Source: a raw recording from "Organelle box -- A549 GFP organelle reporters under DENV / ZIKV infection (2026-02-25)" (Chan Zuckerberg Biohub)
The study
Live human lung adenocarcinoma A549 cells, each well carrying one GFP-tagged organelle marker (EDC4, MAP1LC3B, NCLN, ATP1B3 or GOLGA2), were imaged in 3D every 6 h on a spinning-disk confocal, in two uninfected replicate wells, one Dengue-virus well and one Zika-virus well. The collection allows organelle and cell appearance to be compared across conditions.

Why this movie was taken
It is one uninfected control field (well A4) of the ATP1B3 set, which has 17 control, 9 Dengue and 9 Zika fields. Left: GFP-tagged ATP1B3, a plasma membrane marker, as a maximum projection that may not span the whole cell depth, shown with gamma 0.7; the brightest parts can saturate. Right: label-free phase of the same field, one plane, reconstructed from brightfield. Both panels are grey; 0.352 µm per pixel, each panel about 210 µm wide. There are only 4 frames, at 0, 6, 12 and 18 h after the first; cells can move, divide or detach unseen between them. No virus was added here. Bleaching, drift and focus are uncorrected. Fields of one well may overlap and are not independent replicates. The movie was not chosen for any event.

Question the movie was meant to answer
Without virus, what do the cells' number, shape and position and the ATP1B3 signal look like over 18 h, as a baseline for the infected wells?

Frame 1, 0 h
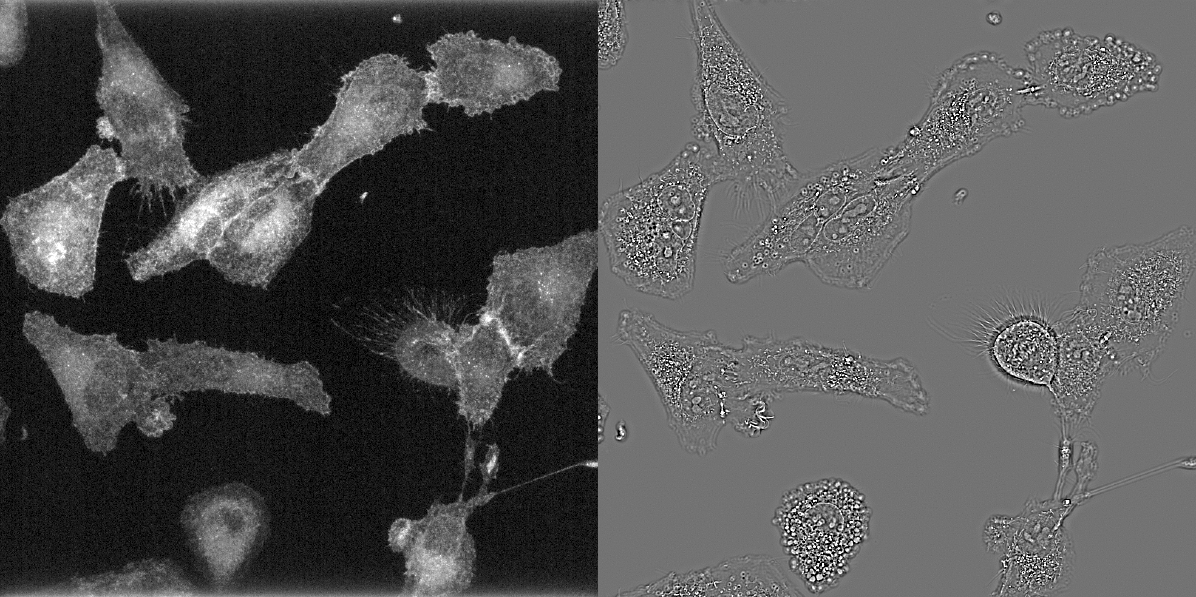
A549 cells, from a human lung adenocarcinoma, are growing here as a sparse culture of about fifteen whole or partial cells, covering a little over a third of the field and with open substrate to move into. ATP1B3 is the β3 subunit of the Na⁺/K⁺-ATPase. From other work, β subunits help the catalytic α subunit fold and reach the surface, where the pump exports three Na⁺ and imports two K⁺ per ATP, sustaining the ion gradients behind cell volume and membrane potential (PMC8192048).

The tagged protein outlines cell edges and fine protrusions, as expected of a surface protein, and is stronger along contacts, where two membranes lie side by side. Bright central haze and puncta probably combine membrane over the thicker cell body with protein in secretory or endocytic compartments, while nuclei stay darker.

Many cells are not smoothly spread. The upper pair carries small ATP1B3-ringed blebs along its edges, and a lone granular cell near the bottom is studded with round, bleb-like profiles, so blebbing is present without virus. The isolated leftmost cell holds two large nuclear profiles with a smaller one between, and one of the central paired cells also has two, so some cells are probably multinucleate.

One cell has rounded up, with a strong phase rim and long ATP1B3-positive fibres, probably retraction fibres left as it drew in. It could be entering mitosis or losing adhesion, since both leave such fibres in other cells (PMC10165398); no chromosomes are clearly resolved to decide. Its weak signal may mean the projection misses its upper part. Nearby, a thin tether suggests a stretched tail or an old division bridge.

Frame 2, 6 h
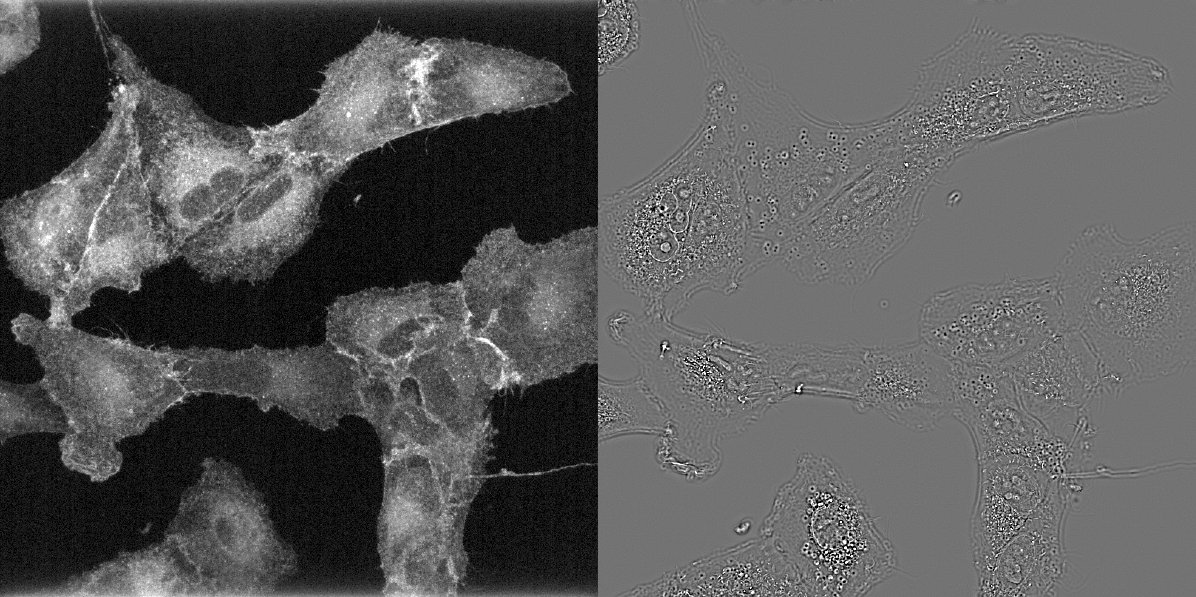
The cells have spread and joined up, so scattered cells are becoming connected groups, and they now cover about half the field. The upper-left cell has probably crawled down into the gap beside the leftmost cell. Its binucleate neighbour, from the central pair, has spread a broad, thin sheet up to meet the thin tail left at the top, although whose tail it is cannot be told. The long horizontal cell now bridges two groups.

The blebs seen on the upper pair have gone, and their narrow contact has widened into a full border. ATP1B3 is strong along several contacts and brightest at this one, where adjoining or overlapping membranes could raise the signal without more protein being made.

The rounded cell is no longer visible, and flat cells fill its area. The lower-right cluster appears to hold one or two more cells than before. Division and re-spreading would fit, but re-attachment without division, or migration from outside the field, could also explain this, and no division is seen.

The compact granular cell below has also flattened and lost most of its edge blebs. In the central pair, nuclei stand out darker, probably through flattening or a changed focal depth; the two abutting nuclear profiles in one of them were already there at 0 h, so they did not arise in this interval. This baseline therefore includes large shape changes without virus.

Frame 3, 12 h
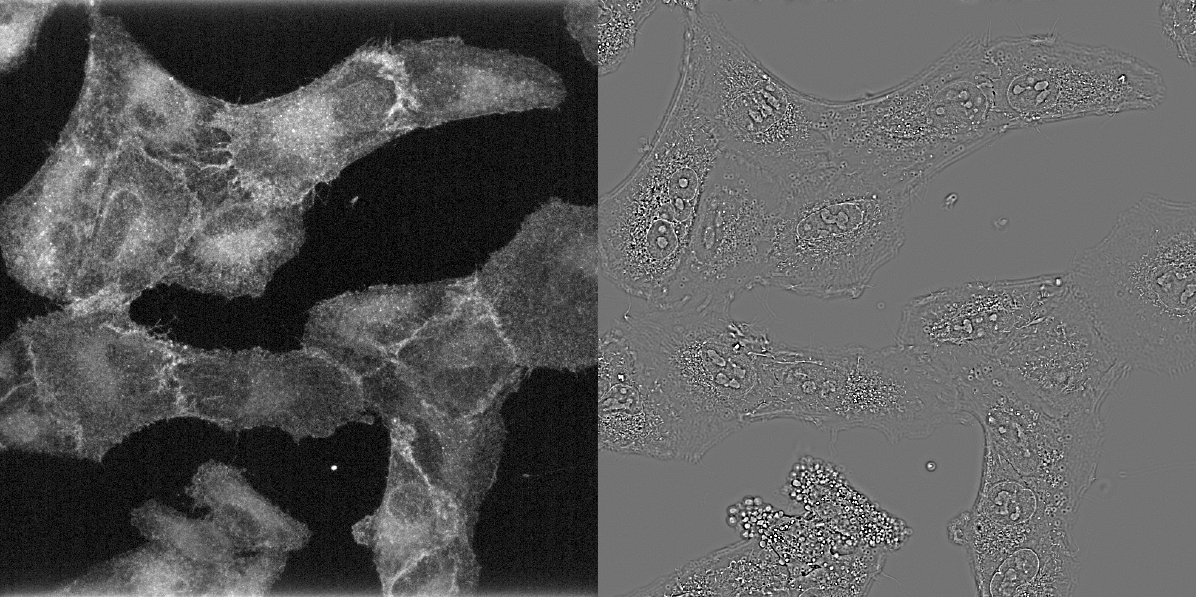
Without virus, the cells are still rearranging into a more continuous patch, now covering nearly three-fifths of the field. The upper-left group appears to hold about four cells at both times, so its closer packing probably comes from crawling and spreading rather than division, although individual identities are uncertain across 6 h. New cell margins have entered at the left edge and the upper-right corner, so migration from outside also adds cells. ATP1B3-rich fingers now cross the junction with the upper pair, probably interdigitating protrusions or fibres left by a shifting contact. The pair's own border remains strong, so some contacts persist while others are remodelled. The leftmost cell keeps its two large nuclear profiles with a smaller one between, within one cytoplasm and with no ATP1B3 border separating them. It stood alone with the same set at 0 h, so a multinucleate cell fits better than two overlapping cells.

The granular cell near the bottom has drawn in again and blebs at its edge, as it did at 0 h, so this looks like a reversible state more than early death. It now forms two blebbing lobes on either side of a notch; this could be one retracting cell or two cells after an unseen division, as a second nucleus is not clear. The right-hand cell has spread a broad lamella, and most of the nearby tether is gone, probably retracted or broken.

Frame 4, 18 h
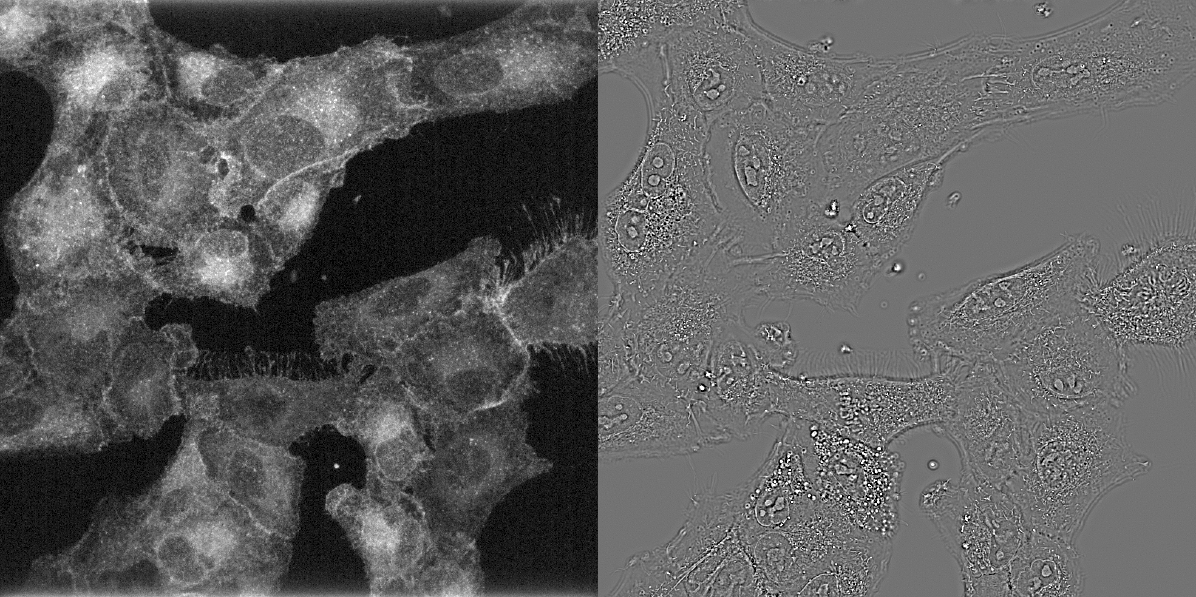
Two cells are probably entering mitosis. The right-hand cell has lost its broad lamella and the bridging cell's upper edge has drawn in, and both leave combs of ATP1B3-positive fibres, probably retraction fibres still anchored by old adhesions while actomyosin pulls the edge back. In both, the nucleoli visible at 12 h are no longer distinct, and thick rod-like profiles now occupy the nuclear area: spread out in the right-hand cell, gathered into a column about 14 µm long in the bridging cell. Condensed chromosomes would look like this, and nucleoli disassemble in open mitosis (PMC4032110), but without a DNA label, retraction with rearranged organelles remains possible.

Cell number has probably also risen through division. The upper-left group and adjoining pair now show about nine main nuclei, up from about seven. Two sets of neighbouring, compact cells, each with a strong perinuclear ATP1B3 patch, sit where single larger cells lay, so they may be sisters. Migration could contribute.

Contacts keep changing: the finger-rich junction has become a closer boundary with small gaps, and the upper pair's strong border has dimmed even relative to the cells beside it, perhaps as membrane overlap decreased.

Two coarsely granular cells, each with a nucleus and with an ATP1B3 border between them, now occupy the notched cell's area. The granular cell may have divided, and early death is less likely; one of them still has bleb-like profiles on its free edge.

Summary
ATP1B3 is a β subunit of the Na⁺/K⁺-ATPase, known from other work to help the pump reach the surface, where it maintains the ion gradients behind cell volume and membrane potential (PMC8192048). Here it marks cell edges, contacts, blebs and fibres, with central haze and puncta that probably combine thicker membrane and internal protein.

At 0 h, about fifteen whole or partial A549 cells lay in small groups with open substrate between them, several of them blebbing and one rounded on long fibres. By 6 h they had spread, mostly lost their blebs and joined into connected groups, and no rounded cell remained. By 12 h ATP1B3-rich fingers crossed one junction, and a granular cell had drawn in and blebbed again, as it had at 0 h. By 18 h more nuclei were visible, the fingered junction was closer, another strong contact had dimmed, and two retracting cells bore combs of fibres and rod-like profiles in place of distinct nucleoli, probably condensed chromosomes at mitotic entry. Crawling and spreading probably drove most of the rearrangement. Division probably added cells, but no separation of daughters was caught.

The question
The movie answers this partly. Number: visible cells rose from about fifteen to over twenty (0 and 18 h), through division, entry from outside or both. Shape and position: cells spread and joined, and covered area rose at every step, from a little over a third of the field to about 70%, although some cells retracted (12 and 18 h) and gaps remained. ATP1B3: the edge pattern persisted in every frame, while contact signal rose and fell and perinuclear patches stood out at 18 h. Average signal within covered area fell by roughly a sixth over 18 h, as thinner spreading could cause, but thickness, focus, saturation and bleaching prevent reading this as protein amount. Death is not established, and the granular cell's blebbing came and went. Two other control fields, one from each well, also filled in over 18 h, without as large a fall in signal. One field with 6 h gaps gives no rates or well-to-well variation; the full set of control fields is needed.

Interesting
1. The leftmost cell keeps two large nuclei, with a smaller profile between them in the earlier frames, from 0 to 18 h. Failed cytokinesis or fusion could produce this. It stood alone at 0 h with no ATP1B3 border inside it, so I am fairly confident they share one cell. DNA and membrane stains in 3D would test this, and continuous imaging would show the origin.

2. One contact in the upper pair is intensely ATP1B3-rich at 6 and 12 h, then dims by 18 h, also relative to the cells beside it. Membranes may overlap and then separate, or the pump may gather there and leave. The change is clear, its cause uncertain. Comparing ATP1B3 with a general membrane dye and E-cadherin in z-stacks would separate these.

3. At 18 h the right-hand and bridging cells have both drawn in on fibres, and both show thick rod-like profiles where nuclei lay, gathered into a column in the bridging cell. Mitotic entry is the likeliest reading, held with moderate confidence; retraction during migration is the alternative. Imaging every few minutes with labelled histone would distinguish them, and blocking Rho kinase would test whether contraction drives the retraction.

